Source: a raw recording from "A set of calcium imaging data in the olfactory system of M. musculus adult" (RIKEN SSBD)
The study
In vivo two-photon GCaMP imaging of the adult mouse olfactory system (sensory neuron cell bodies, their axon terminals in glomeruli, mitral/tufted cells), comparing activity during nasal airflow and during odors.

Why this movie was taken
It is one trial of many in a series on mechanosensory (airflow) responses, not chosen for what it shows. It films sensory neuron cell bodies in the olfactory epithelium (site inferred from the folder name 'OE_odor'); GCaMP (variant not recorded) brightens when calcium rises. Artificial sniffing, one cycle per 0.6 s (inferred), then probably an unnamed odor; stimulus times are not recorded, and onset near 49 s is only inferred from sampled trials of the series. Both panels show the same 509 x 24 µm strip, 0.66 µm per displayed pixel. Top: fluorescence, lightly smoothed. Bottom: dF/F against the 42-47 s mean, blurred: black no change, red +18%, yellow +48%, white +90% or more, blue -15%, cyan -30%. 282 frames, 0.106 s apart, each the mean of 3 scans, from 30.0 to 59.8 s of a 60 s recording. No motion or bleaching correction; airflow may move tissue. The baseline lies within the filmed period, so dF/F is relative to that window.

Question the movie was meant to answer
Does calcium in these cells change during artificial sniffing or around the probable odor time, and if so where, when and for how long?

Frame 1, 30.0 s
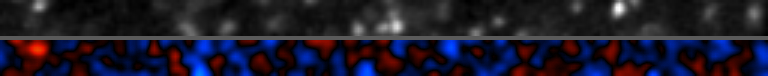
The strip crosses a field of olfactory sensory neuron cell bodies in the epithelium of a living mouse. Each neuron sends a dendrite to the nasal surface, where its cilia carry the receptors, and an axon to a glomerulus in the olfactory bulb. In other work, odor binding acts through the G protein Golf and adenylyl cyclase III to raise cAMP, which opens CNG channels; calcium entry, chloride efflux and spiking follow, and voltage-gated channels bring calcium into the soma, where GCaMP reports it. Some of these neurons also respond to airflow pressure, apparently through the same cAMP cascade. The trial asks whether artificial sniffing alone moves somatic calcium, and whether the probable odor later recruits particular cells.

At present the population shows no concerted activity. A dozen or so round somata stand out from dim neighbours, which may reflect higher resting calcium, more GCaMP or better focus. Small rises and falls are intermixed across the strip at a scale expected from noise in dim tissue. One stronger rise lies near a bright soma at one end, so that neuron may hold more calcium than in its later 42-47 s baseline, but a slight tissue shift could produce the same signal, and one frame cannot tell them apart.

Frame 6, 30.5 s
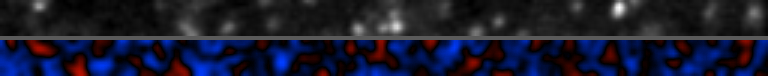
The neurons remain at rest as a population over most of one presumed sniff cycle (0.6 s), and no group of somata brightens together, so this half second gives no sign of a shared airflow response. A single cycle is too short to rule out a weak one.

The rise at the bright soma near one end now looks more than single-frame noise, because it recurs at roughly +15 to +25% from 30.0 to 30.4 s before weakening at 30.5 s. That neuron may hold somewhat more calcium than in its later baseline. However, its body also sits about half a micrometre from its baseline position, so displacement is at least as likely. One weaker frame settles neither.

Beside an elongated soma farther along, a decrease persists next to a weaker increase. This pairing suggests that the tissue sits slightly displaced from its baseline position, rather than calcium falling there. The slight, widespread dimming at 30.5 s could likewise reflect a small focus change or noise. Brief rises elsewhere vanish within a frame, too fast for typical somatic GCaMP decay.

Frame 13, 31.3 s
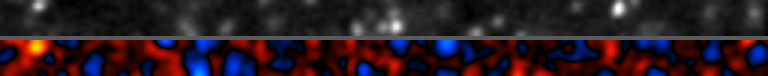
The neuron near one end stays above its later baseline, though higher calcium is only one reading because its body also sits slightly displaced. Its signal weakens around 30.8 s, then climbs to nearly +50% at 31.3 s. A new spike burst, letting calcium in through voltage-gated channels, could produce that last step; if so, GCaMP should decay over several frames.

Part of the step is shared, however: at 31.3 s much of the strip, including dim tissue between somata, shifts slightly upward within one frame, and a bright soma in the middle of the strip rises by about 14% in the same frame. Such an abrupt, diffuse change fits a focus shift or noise better than many neurons firing together. The decrease beside the elongated soma also persists, still favouring displaced tissue there.

After about two presumed sniff cycles, no group of neurons shows a repeating rise that would indicate an airflow response.

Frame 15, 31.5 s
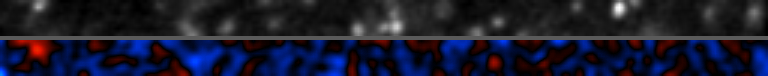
The neuron near one end probably did not fire a burst at 31.3 s, because its signal fails the test of slow decay. It drops from nearly +50% to roughly +25% within one 0.1 s frame and then holds near +20% at 31.5 s, whereas somatic GCaMP loaded by spikes would usually decay over several frames. The sustained part stays above baseline while most of the strip falls below. Modestly higher calcium than in the later baseline could do this, but so could the small offset of this soma from its baseline position.

The rest of the population swings from slightly above to slightly below baseline over these 0.2 s, dim tissue between somata included. So many neurons losing calcium together this quickly is unlikely; a small focus change, perhaps from airflow moving the epithelium, or shared noise explains it better. No separate group of somata responds, so there is still no evidence of airflow-driven calcium entry.

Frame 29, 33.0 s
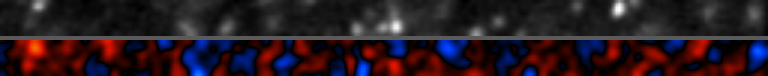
The population still shows no airflow-evoked calcium response, but the tissue may be moving with the sniff. Much of the strip, dim regions between somata included, sits slightly below baseline around 31.5-31.7, 32.2 and 32.8 s, rises part of the way back at 32.0 s and goes above baseline at 33.0 s, with a mixed state at 32.4 s. These swings are compatible with the presumed 0.6 s cycle, although too few cycles have passed to establish a rhythm. Airflow could rock the epithelium through the focal plane; calcium clearing from so many somata within 0.2 s is less likely.

The neuron near one end follows the same swings: its excess is clear at 32.0 s, small at 32.2 s, almost absent at 32.8 s and strong again, about +30%, at 33.0 s. Displacement could therefore explain much of its signal. The persistent decrease beside the elongated soma likewise still points to an offset from the later baseline position.

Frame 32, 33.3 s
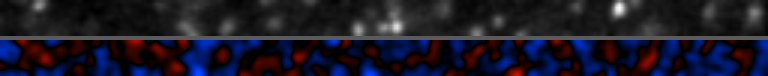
The sensory neurons still show no shared calcium response, and the swing of the whole tissue comes round again. Somata and the dim tissue between them go from mostly slightly above baseline at 33.0 s, through a mixed state, to mostly slightly below by 33.2-33.3 s. The earlier low phases came near 31.6, 32.2 and 32.8 s, so this spacing strengthens the idea that the epithelium shifts with the presumed 0.6 s sniff. It remains a weak rhythm, close to the noise.

The neuron near one end falls stepwise, from roughly +30% to about +20% at 33.1-33.2 s, then to about +10% at 33.3 s. A fall over 0.3 s could be GCaMP decaying after a small calcium rise, perhaps one tied to airflow. However, its neighbourhood dims in parallel, so motion of this soma through focus is at least as likely. The decrease beside the elongated soma persists throughout, as expected from a standing displacement.

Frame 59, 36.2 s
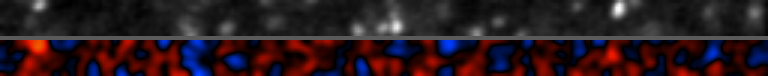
The sensory neurons get through another five or so presumed sniff cycles without a lasting calcium rise, either across the population or in a separate group of somata. The strip is mixed or slightly low at 33.8-34.2 s, sits mostly slightly below baseline around 35.2-35.7 s, then shifts upward at 36.2 s, dim tissue included. This is compatible with the epithelium moving with airflow, but samples about 0.5 s apart cannot confirm a 0.6 s rhythm.

The neuron near one end again shows the largest rise. It is modestly raised at 33.8 s, close to +10% through 34.2-35.7 s, and near +30% at 36.2 s, centred on its soma. Spike-driven calcium entry is possible, but the simultaneous tissue-wide rise makes movement at least a partial cause; a slow decay while its surroundings fall would favour calcium. The decrease beside the elongated soma persists, still suggesting a standing offset.

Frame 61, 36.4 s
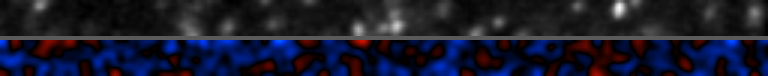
The sensory neurons again swing down together without a shared calcium response, and the neuron near one end fails the test set at 36.2 s. Instead of decaying slowly while its surroundings fall, its soma drops from about +30% to roughly +20% at 36.3 s and +10% or less at 36.4 s. Over the same 0.2 s, the strip passes from mostly slightly above baseline, through a mixed state, to mostly slightly below, dim tissue between somata included. Tissue movement, probably with airflow, explains this parallel fall best. A small calcium transient in that neuron remains possible, since the GCaMP variant is unknown and a fast one could decay nearly this quickly.

The decrease beside the elongated soma, clear at 36.2 s, breaks up by 36.3 s and no longer stands out from its dimmer surroundings at 36.4 s. The offset I called standing therefore probably varies as the tissue moves.

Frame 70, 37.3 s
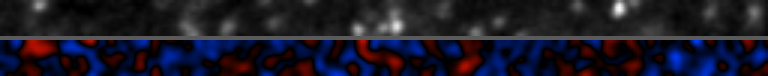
The sensory neurons still show no lasting calcium response, and this stretch of the tissue-wide swing is too irregular to test the sniff link by itself. The strip climbs from mostly below baseline at 36.4 s, through mixed states, to mostly above at 37.0 s, somata and dim tissue alike, then falls back to mostly below by 37.3 s. A strict 0.6 s rhythm would have put a low near 37.0 s. Averaged over the 7 s so far, a weak component near 0.6 s remains at the edge of detection beside slower swings, so sniff-linked movement and irregular movement or shared noise probably add together.

The neuron near one end follows the peak at 37.0 s, near +25%, but stays modestly raised from 36.6 to 37.3 s, including when most of the strip is low. That leaves room for slightly higher calcium, though its neighbourhood is raised too, so local displacement remains possible.

The decrease beside the elongated soma returns at 37.0 s, even as most tissue is up, and flickers afterwards. This favours local tissue displacement over a uniform dimming.

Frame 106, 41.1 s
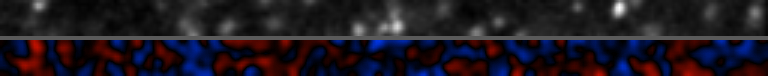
The sensory neurons remain without an airflow-evoked calcium response that lasts or recruits a group of somata. The strip is mixed at 38.0 s, leans slightly below baseline at 38.6 s, and is mixed again through 41.1 s, with no bright soma departing from this flicker. These samples fall about 0.6 s apart, close to the presumed sniff period, so they catch nearly the same phase each time. They argue against a slow build-up of calcium over repeated sniffs, but cannot reveal changes within a cycle.

The neuron near one end is raised at 38.0 s, near baseline at 38.6 s, and modestly raised in most later samples. Slightly higher calcium than in its later baseline is possible, but displacement remains as likely.

The decrease beside the elongated soma varies in strength, often paired with an increase on its other side. A faint soma farther along also dips at 38.0 s while a neighbour rises, then weakens. Both suggest small local displacements or noise.

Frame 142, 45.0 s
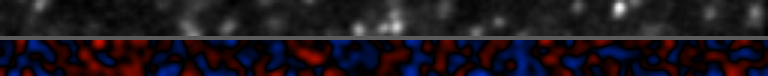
The sensory neurons still show no lasting calcium rise before the probable odor. Somata and the dim tissue between them sit slightly below baseline at 41.8-42.4 s, are mixed at 43.0 s, mostly above at 43.7 s and mixed again by 45.0 s. Samples 0.64 s apart slip slowly through a 0.6 s cycle, so part of this slow swing may be the sniff movement seen at successive phases; irregular movement and noise supply the rest. Averaged over the 15 s so far, the shared brightness does carry a 0.6 s rhythm, under 1% in amplitude and present in dim tissue too, which fits sniffing that rocks the epithelium better than calcium entering somata.

The neuron near one end is raised at 41.1 s, near or slightly below baseline at 41.8-42.4 s and raised at 43.7 s, then falls back. Its soma looks compact when raised but slanted and dimmer at 42.4 and 45.0 s, as if sampled at a slightly different position, which favours displacement over calcium entry.

The decrease beside the elongated soma no longer persists. From 42 s the tissue is inside its own baseline window, so a standing offset should shrink; this says nothing about calcium recovering.

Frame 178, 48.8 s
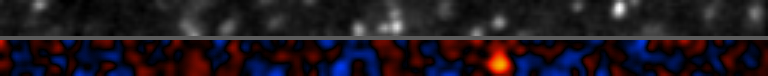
A single sensory neuron now takes up calcium while its neighbours do not, the first convincing cell-specific rise in this movie. Its soma, a modestly bright one, shows nothing beyond flicker through 48.4 s, then climbs to about +20% at 48.5 s, +35% at 48.7 s and +40% at 48.8 s. The rise is centred on the soma, which brightens in place without changing shape, while the tissue-wide signal stays near baseline. That separates it from the tissue-wide swings, such as the slight general rise at 47.5 s, and makes movement a poor explanation.

The likely route is spiking that opens voltage-gated calcium channels. The timing, just before the inferred onset near 49 s, fits early odor binding, probably at a receptor few neighbours share, since each neuron typically expresses one receptor type. In three other trials of this strip the same soma begins to rise within about 0.1 s of the same time, so an event locked to the trial is far likelier than spontaneous firing. A change in airflow delivered at that moment remains possible, because stimulus times are not recorded.

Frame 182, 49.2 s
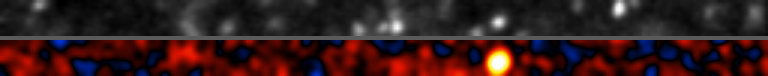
The responding neuron is still loading calcium, and its rise persists. Its soma climbs in every frame, from about +40% through roughly +55-85% to +90% or more at 49.2 s, where the scale saturates and could hide further rise. Through 49.1 s the surrounding tissue stays flat or slightly low, so movement cannot explain the climb. The tissue-wide upward shift at 49.2 s probably adds a little to the last step.

A build-up over several tenths of a second fits a train of spikes repeatedly opening voltage-gated channels, though slow GCaMP binding would also smooth a short burst. This soma showed no comparable rise in the earlier sniffing frames, so odor is more likely than steady airflow alone.

A second, much weaker responder probably joins. Dim tissue at one end of the elongated soma rises to about +15-20% from 49.0 s, roughly half a second after the first neuron, and before the tissue-wide shift. The same spot rises at nearly the same time in three other trials of this strip, so calcium entry, in a dim neighbour or a process of the elongated cell, is likelier than displacement.

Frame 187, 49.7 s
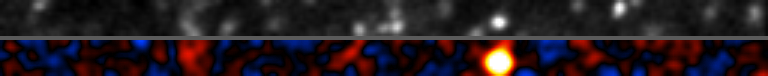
The responding neuron keeps gaining calcium even as the tissue around it falls, so its rise does not depend on the tissue-wide shift at 49.2 s. The saturated core over its soma more than doubles in area by 49.7 s and the soma itself brightens, while the rest of the strip goes from mostly raised to nearly flat by 49.5 s. Calcium has now risen for about 1.2 s, two presumed sniffs, with no clear dip between cycles. Continued spiking driven by odor could sustain this, though slow GCaMP kinetics would merge separate bursts.

A weak extension of the rise on one side of the soma recurs from 49.3 s. It may be calcium in the dendrite or axon, or simply out-of-focus light.

The weak second response at one end of the elongated soma stays near +15-20% in every frame while its surroundings drop. A tissue shift would have fallen with them, so slight calcium entry is now the better reading, although the elongated shape still allows a small contribution from displacement.

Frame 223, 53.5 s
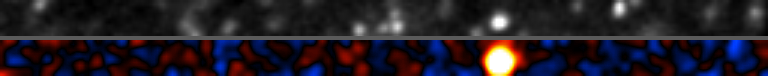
The responding neuron holds its high calcium rather than recovering, now about 5 s after its rise began. The saturated core over its soma broadens until about 52 s, then stays much the same size through 53.5 s, and the soma remains bright. GCaMP decay alone is unlikely to sustain a rise up to 52 s, so calcium probably keeps entering through repeated spiking, as expected if odor is still driving the receptor. In other work, prolonged cAMP causes calmodulin-dependent adaptation of CNG channels (PMC7198493), yet sensory neurons given odor pulses at 2 Hz for 10 s kept firing at a steady level after a stronger start (PMC7198493). Only a few percent has been lost here by 53.5 s, judged at the unsaturated edge of the soma.

The weak response at one end of the elongated soma peaks near +20-25% around 50.4 s, then fades to below about +10% by 53.5 s, even though much of the tissue rises at 52.3 s. This slow, independent decay supports a weak calcium response that adapts sooner. A third, fainter rise of about 10%, in dim tissue beside a bright soma between the two responders, appears around 50 s and persists; it recurs in two other trials, so it may be another weak responder.

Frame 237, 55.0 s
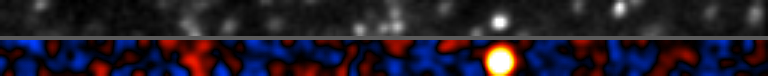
The responding neuron still holds high calcium more than 6 s after its rise began, but it has started to decline. Its core stays saturated yet is narrower by about a fifth in area than at 53.5 s, and the unsaturated edge of the soma has lost roughly an eighth of its signal. Adaptation, or an odor that has ended or weakened, could cause this; spiking probably continues, because the fall is slow. The core changes only slightly when the tissue lifts broadly at 54.1 s and drops back by 54.3 s, which separates this neuron's calcium from tissue movement or shared noise.

The lower, slanted part of the elongated soma shows a rise that recurs at about +20% at 53.8, 54.5 and 55.0 s but is weaker between. This is the place that lay below baseline at the start of the movie, and a decrease beside it recurs in most frames, so a small sideways displacement is likelier than calcium entry. No other neuron is clearly recruited, so the response remains very sparse.

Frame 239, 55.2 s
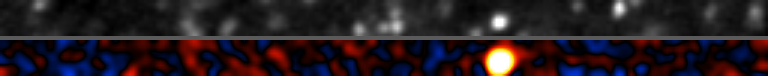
The responding neuron keeps its calcium high, with a saturated core that barely changes over these 0.2 s. That is too short to follow the slow decline suggested at 55.0 s, so it neither supports nor weakens adaptation. Continued spiking with calcium entry through voltage-gated channels is still likely, although slow clearance after a weakening odor could look similar.

The weak rise on one side of this soma stays at about +12-15%, changing by no more than flicker between frames. It has kept the same direction since 49.3 s and appears in three other trials of the strip, so a calcium-filled dendrite or axon, or a dim overlying part of the cell, is at least as likely as out-of-focus light.

The slanted part of the elongated soma weakens from just under +20% to about +10% as much of the strip drifts slightly upward. The decrease beside it also lessens, as expected if the tissue moved back toward its baseline position, but both changes are close to flicker. No further neuron is recruited.

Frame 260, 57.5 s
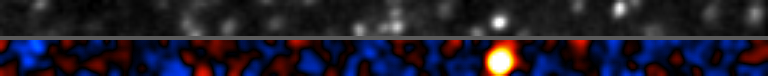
The responding neuron still holds high calcium 9 s after its rise began, but its slow decline is now plain. Its core stays saturated yet has lost about a quarter of its area since 55.2 s, and the unsaturated edge of the soma has fallen to about two thirds of its peak near 52 s. The brightest other soma in the strip has lost only a few percent, so bleaching or focus drift cannot explain it. Adaptation of the odor response is likely, though odor that had ended or thinned, followed by slow calcium clearance, would look the same.

A decrease of roughly 10-20% settles around the soma near the end of the strip from 56.0 s and recurs, varying in strength, through 57.5 s. This is the neuron that stood above baseline at the start. In other work, some odors suppress sensory neurons, but a slow drift from above to below baseline fits tissue displacement at least as well.

The slanted part of the elongated soma stays weakly raised, with a decrease beside it by 57.5 s, again favouring movement over calcium entry. No further neuron is recruited.

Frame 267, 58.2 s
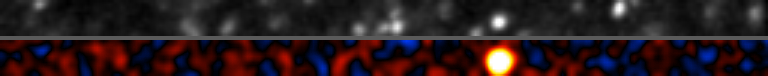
The responding neuron still holds its calcium high almost 10 s after its rise began. Its saturated core flickers around the same size from 57.5 to 58.2 s, while the unsaturated edge of the soma falls a little further, to about 60% of its peak. So the decline continues slowly, and 0.7 s is too short to see more. Its core does not grow when the rest of the strip shifts upward at 58.1-58.2 s, dim tissue included, which is the familiar shared swing rather than new recruitment.

The decrease at the soma near the end of the strip is strong at 57.5 s, weak at 57.6 s, about -20% again at 58.0 s, and shrinks as the tissue lifts by 58.2 s. Calcium reported by GCaMP should not usually reverse this fast, so odor suppression loses support to movement or noise. The weak rise in the slanted part of the elongated soma also no longer stands out by 58.2 s.

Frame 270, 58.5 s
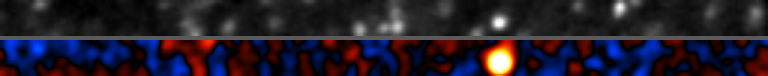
The responding neuron still holds its calcium high, now 10 s after its rise began, while the tissue around it swings down again. Its saturated core narrows slightly at 58.4-58.5 s as most of the strip goes from leaning above baseline to mixed or slightly below, so part of that step may be shared; it is also in line with the slow decline since about 52 s. Some spiking and calcium entry probably continue, with adaptation or a fading odor lowering them.

The weak rise on one side of the soma is still present at about +10-15%. Its outline flickers, but its direction does not, so a dendrite or axon remains as plausible as out-of-focus light.

The largest decrease, about -15 to -20%, surrounds the soma at the end farthest from the responding neuron and spreads into nearly dark tissue beside it. It varies from frame to frame and includes tissue without cell bodies, which movement or noise explains better than odor suppressing individual neurons.

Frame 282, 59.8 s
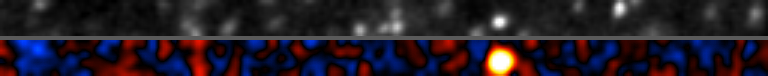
The responding neuron still holds its calcium clearly above baseline when the movie ends, about 11 s after the rise began, but it is recovering slowly. Its saturated core changes little from 58.5 to 59.8 s, including when the tissue leans upward at 59.0 s. The unsaturated edge of the soma, however, is down to little more than half its peak near 52 s. Adaptation, or slow clearance after an odor that ended, could produce this; without stimulus times the two cannot be told apart.

Around the soma at the end farthest from this neuron, a decrease recurs in every frame, deepening to about -25% at 59.2 s and weakening by 59.4 s. The quick swings, the strip's edge so close by and this soma's slow shift in position all favour movement over odor suppression. The slanted part of the elongated soma is again weakly raised, without a steady course.

Overall, one neuron shows a strong lasting response near the probable odor time, and one or two dim sites show weak ones. Sniffing alone evokes no clear calcium response, though weak changes could hide in the shared swings.

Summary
Olfactory sensory neurons detect odor, and in some cases airflow, on nasal cilia. In other work, cAMP opens CNG channels, and the resulting spikes bring calcium into the soma, where GCaMP reports it. From 30 to about 48.4 s, the somata here showed no lasting or group calcium rise. Somata and the dim tissue between them swung together, partly with a 0.6 s rhythm under 1% in amplitude and a sideways rocking of about 0.1 µm, which suggests sniffing moving the tissue. One soma near an end seemed raised early, but it sank steadily below baseline as the tissue drifted.

From 48.5 s one modestly bright neuron loaded calcium. It passed +90% at 49.2 s, peaked near 52 s, then declined slowly to little more than half its peak by 59.8 s, still clearly raised. Odor-driven spiking is the likeliest cause. A dim site at one end of an elongated soma rose to about +15-20% from 49.0 s and faded to about +5%; a third site rose by about 10%. Full recovery of the main responder was not filmed.

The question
The movie answers most of it. Near the probable odor time, calcium rises strongly in one neuron, from 48.5 s to the end, so for at least 11 s, and weakly in one or two other places. Three other trials of the strip show the same main responder within about 0.1 s of the same time, and the second site near 49 s, so spontaneous firing is unlikely. Odor remains an inference, because stimulus times are not recorded and airflow could have changed at the same moment. Sniffing evokes no clear calcium response from 30.0 to 48 s. The sniff-paced signal reaches about 4% in some somata but has opposite phase in others, as movement would give. Small airflow responses could hide in it, and tonic ones in the baseline, which was probably taken during sniffing. Saturation hides the responder's true peak.

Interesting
1. The responder falls by nearly half between 52 and 60 s, with a decay constant near 10 s, while the brightest other soma loses only a few percent. Adaptation of CNG channels, known from other work (PMC7198493), or slow clearance after odor offset could do this. I am confident of the decline, which repeats in three other trials, not of its cause. Timed odor offset and a faster indicator would test it.

2. The response is very sparse: one strong neuron and one or two weak sites, the weak one starting about half a second later and fading sooner. Receptors with different sensitivity to the odor could explain this. I am fairly confident for this strip only. A concentration series and receptor sequencing of the responders would test it.

3. The end soma raised at 30.0 s is below baseline at 59.8 s, while part of the elongated soma goes from lowered to raised. The tissue there shifts by roughly 1 µm over the 30 s, so slow drift is likelier than odor suppression. A calcium-insensitive fluorophore and motion correction would separate them.

